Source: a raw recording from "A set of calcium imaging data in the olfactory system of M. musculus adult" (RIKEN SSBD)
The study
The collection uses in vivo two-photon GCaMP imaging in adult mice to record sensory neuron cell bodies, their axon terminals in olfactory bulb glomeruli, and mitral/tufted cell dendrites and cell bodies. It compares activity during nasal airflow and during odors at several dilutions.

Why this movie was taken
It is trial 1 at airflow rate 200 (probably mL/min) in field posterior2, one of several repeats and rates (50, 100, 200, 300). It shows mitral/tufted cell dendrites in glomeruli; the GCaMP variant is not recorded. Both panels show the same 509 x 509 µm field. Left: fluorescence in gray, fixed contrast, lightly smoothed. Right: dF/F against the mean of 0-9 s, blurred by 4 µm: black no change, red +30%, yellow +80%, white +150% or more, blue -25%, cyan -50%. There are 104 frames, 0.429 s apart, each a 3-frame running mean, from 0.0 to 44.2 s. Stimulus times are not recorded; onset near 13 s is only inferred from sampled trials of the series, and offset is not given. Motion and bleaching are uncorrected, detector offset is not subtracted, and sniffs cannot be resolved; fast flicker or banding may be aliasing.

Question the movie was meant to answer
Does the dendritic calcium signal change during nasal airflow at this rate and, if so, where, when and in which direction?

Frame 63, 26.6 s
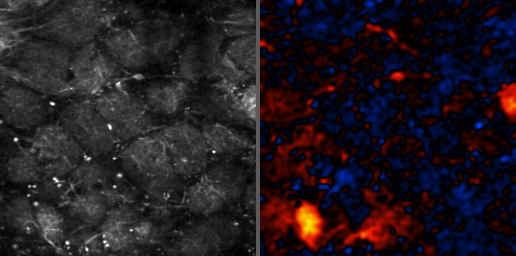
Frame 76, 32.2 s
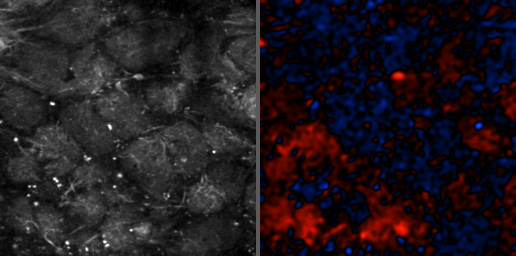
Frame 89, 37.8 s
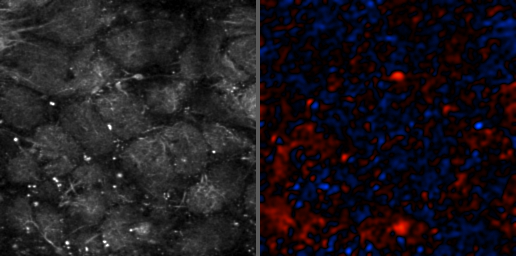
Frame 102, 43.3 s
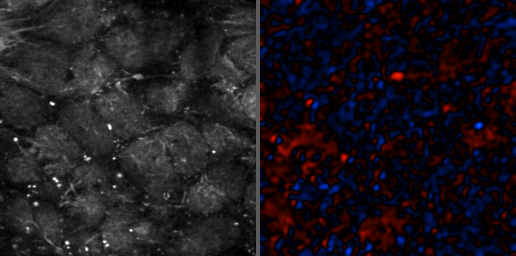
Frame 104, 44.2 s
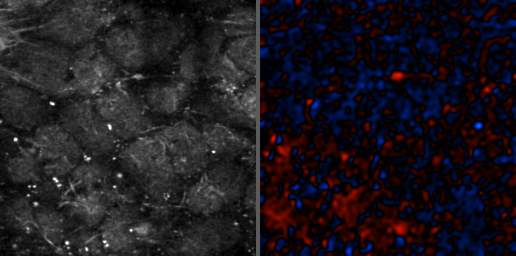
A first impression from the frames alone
One cell-like element switches on after the airflow response ends and stays on to the end of the movie. Seen: the swelling is absent or slightly low until about 24.9 s, is clear by 26.2 s, and is still bright at 44.2 s. That is about 18 s, far longer than the edge-tuft off-response. Its process on the round-tuft side fades and returns (weak at 41.6 s, visible again at 42.9-43.3 s). At 32.2-33.9 s part of the round tuft beside it is weakly raised. Established: external tufted cells sit between glomeruli and can burst or hold plateau potentials. Inference: it could be an external tufted cell of the round tuft, driven into a long-lasting off-triggered state, a possible single-cell memory of stimulus end. The notes say the onset delay recurs in repeats, so the state must reset between trials. Caution: the granule pairs also persist to the end, so a lasting small focal shift could add to the late plateau.

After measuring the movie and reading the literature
One cell stays bright after airflow stops
In a mouse smell centre, one small cell brightened about two seconds after the response to nasal airflow ended in all six recordings examined and was still above its starting level about 18 seconds later, holding steady in four recordings and fading by half in two.

Untested first: breathing, stimulus times, cell type, voltage and axial motion are not recorded, so cause and mechanism cannot be tested here; nor can a trial without airflow.

When air flows through the nose most glomeruli in this field light up, and at about 24 s they go dark. A small spindle-shaped cell in a dark gap then steps up. This happens in 6 of 6 trials, at rates 100, 200 and 300, first crossing threshold at 25.3-26.2 s. The step is 0.50-0.74 of baseline, against at most 0.22 for the largest baseline step measured the same way. The cell is still raised at the end in 6 of 6. It holds a plateau in 4; in 200_4 and 100_2 it falls to about half. Five trials start within 4% of baseline, so the state resets; this movie starts 9% high.

Could processing have made it? The 3-frame running mean can blur the step by under half a second but cannot make an 18 s rise. The view is a single plane, not a projection. Background choice strongly changes the dip during airflow, from none in one raw trial to over-subtraction, but not the rise. Lateral drift settles before the step. Against my reading, the two highest plateaus occur in the trials where granules and sharpness fell most (n=6, not significant), so axial shift may add to the height.

Three parts of the first description need correcting. The cell is visible throughout. Its right process passes above the round tuft, which is at baseline afterwards, toward a dimmer glomerulus. It is not the only lasting structure: left-edge glomeruli stay raised 10-20 s. It is the most sustained: of 75 OFF tiles elsewhere, none exceeds a median late/early ratio of 0.60, against 0.90 for the soma.

The simplest account, by inference, is a juxtaglomerular neuron held down during airflow and released afterwards. Nearest known is PMC13066794: inverted, lasting OFF responses to odors in mitral/tufted glomeruli. Transient OFF cells and rebound spiking (PMC3578271) and long bursts in mitral cells (PMC4254087) are also published. What is left as new is one cell, odorless airflow, and a rise of at least 18 s. The source paper could not be read.

'External tufted cell', 'plateau potential' and 'memory' are not demonstrated. Continuing input or changed breathing could drive the cell. Longer recordings with varied airflow duration, a breathing trace, a z-stack and whole-cell recording would decide. The claim covers one cell in one field.

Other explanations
1. Continuing input: the cell follows a lasting change in breathing, arousal or receptor input after airflow. ~40%, overlaps with the best explanation. For: left-edge glomeruli stay raised 10-20 s. Against: the round tuft and most of the field are at baseline, and no glomerulus correlates consistently with the soma. No breathing trace, so not testable.
2. Labelled periglomerular, short-axon or glial cell: ~25%. Two-sided interglomerular processes would fit a short-axon cell; the line is not recorded.
3. Slow calcium or indicator clearance: ~7%. OFF tiles elsewhere have a median late/early ratio of 0.18, the soma 0.90; but this cell's own clearance was not measured, and two trials do decay.
4. Focus or lateral shift as sole cause: ~4%. For: trials with the dimmest late granules (200_1 0.92, 300_2 0.93) have the highest plateaus (rho -0.6, p 0.21, n=6), and sharpness also fell in those two (0.81, 0.82), so axial shift may add to trial-to-trial height. Granules change by 0 to -12% at offset, partly from lost surround light. Against: 6/6 timing, a 2-s step of 0.50-0.74, and inconsistent sign of soma-granule correlation. No z-stack, so axial shift is not excluded as a contributor.
5. Spontaneous bursts coinciding with offset: <2%, given 6/6 timing.

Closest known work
Nearest: PMC13066794 (opened passages). Mouse mitral/tufted glomerular dendrites have OFF responses anticorrelated with ON and rebound after suppression, which it suggests may be release of inhibition. Odor stays decodable 10-15 s with random order and through the 55 s interval with repeats. Same: sign inversion, persistence. Differs: odors not airflow, glomerular ROIs not one cell, decoding not a flat plateau.
PMC3578271 (opened passages): juxtaglomerular OFF cells in vivo (3% of responders), and rebound spiking after inhibition in 4/7 neurons. Same: probable cell class. Differs: OFF rises are transient, stimulus is odor.
PMC4254087 (opened passages): rat mitral cells with >100 s bursts; excitatory odors can trigger them, and a cell inhibited by 40 s of odor resumed its burst on termination. Differs: deep mitral cells, no airflow-offset locking; non-mitral cells nearby did not burst.
PMC6620393 (abstract only): tufted-like vasopressin cells primarily inhibited by nerve stimulation.
Left as new: one interglomerular cell, odorless airflow, an offset-locked rise lasting >=18 s and more sustained than any other OFF tile in the field.

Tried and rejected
Drift/focus as sole cause: rejected, but an axial contribution to plateau height is not excluded. The neighbour soma is a weaker control than first thought: it steps 7-29% at offset, returning to baseline. Membership of the round tuft: rejected. A parent glomerulus by correlation: no consistent partner; the upper-right one varies in sign (-0.53 to +0.51). The correlation maps also show weak extra patches (positive near x200, y200; negative at lower left), so 'only the cell' would be too strong. Left-process ROI (x115-128): mixed with other tissue, no clear step, so its membership rests on the difference image only. Being the only persistent structure: rejected. Flat plateau in every trial: rejected, 4/6. A first script failed on an import.

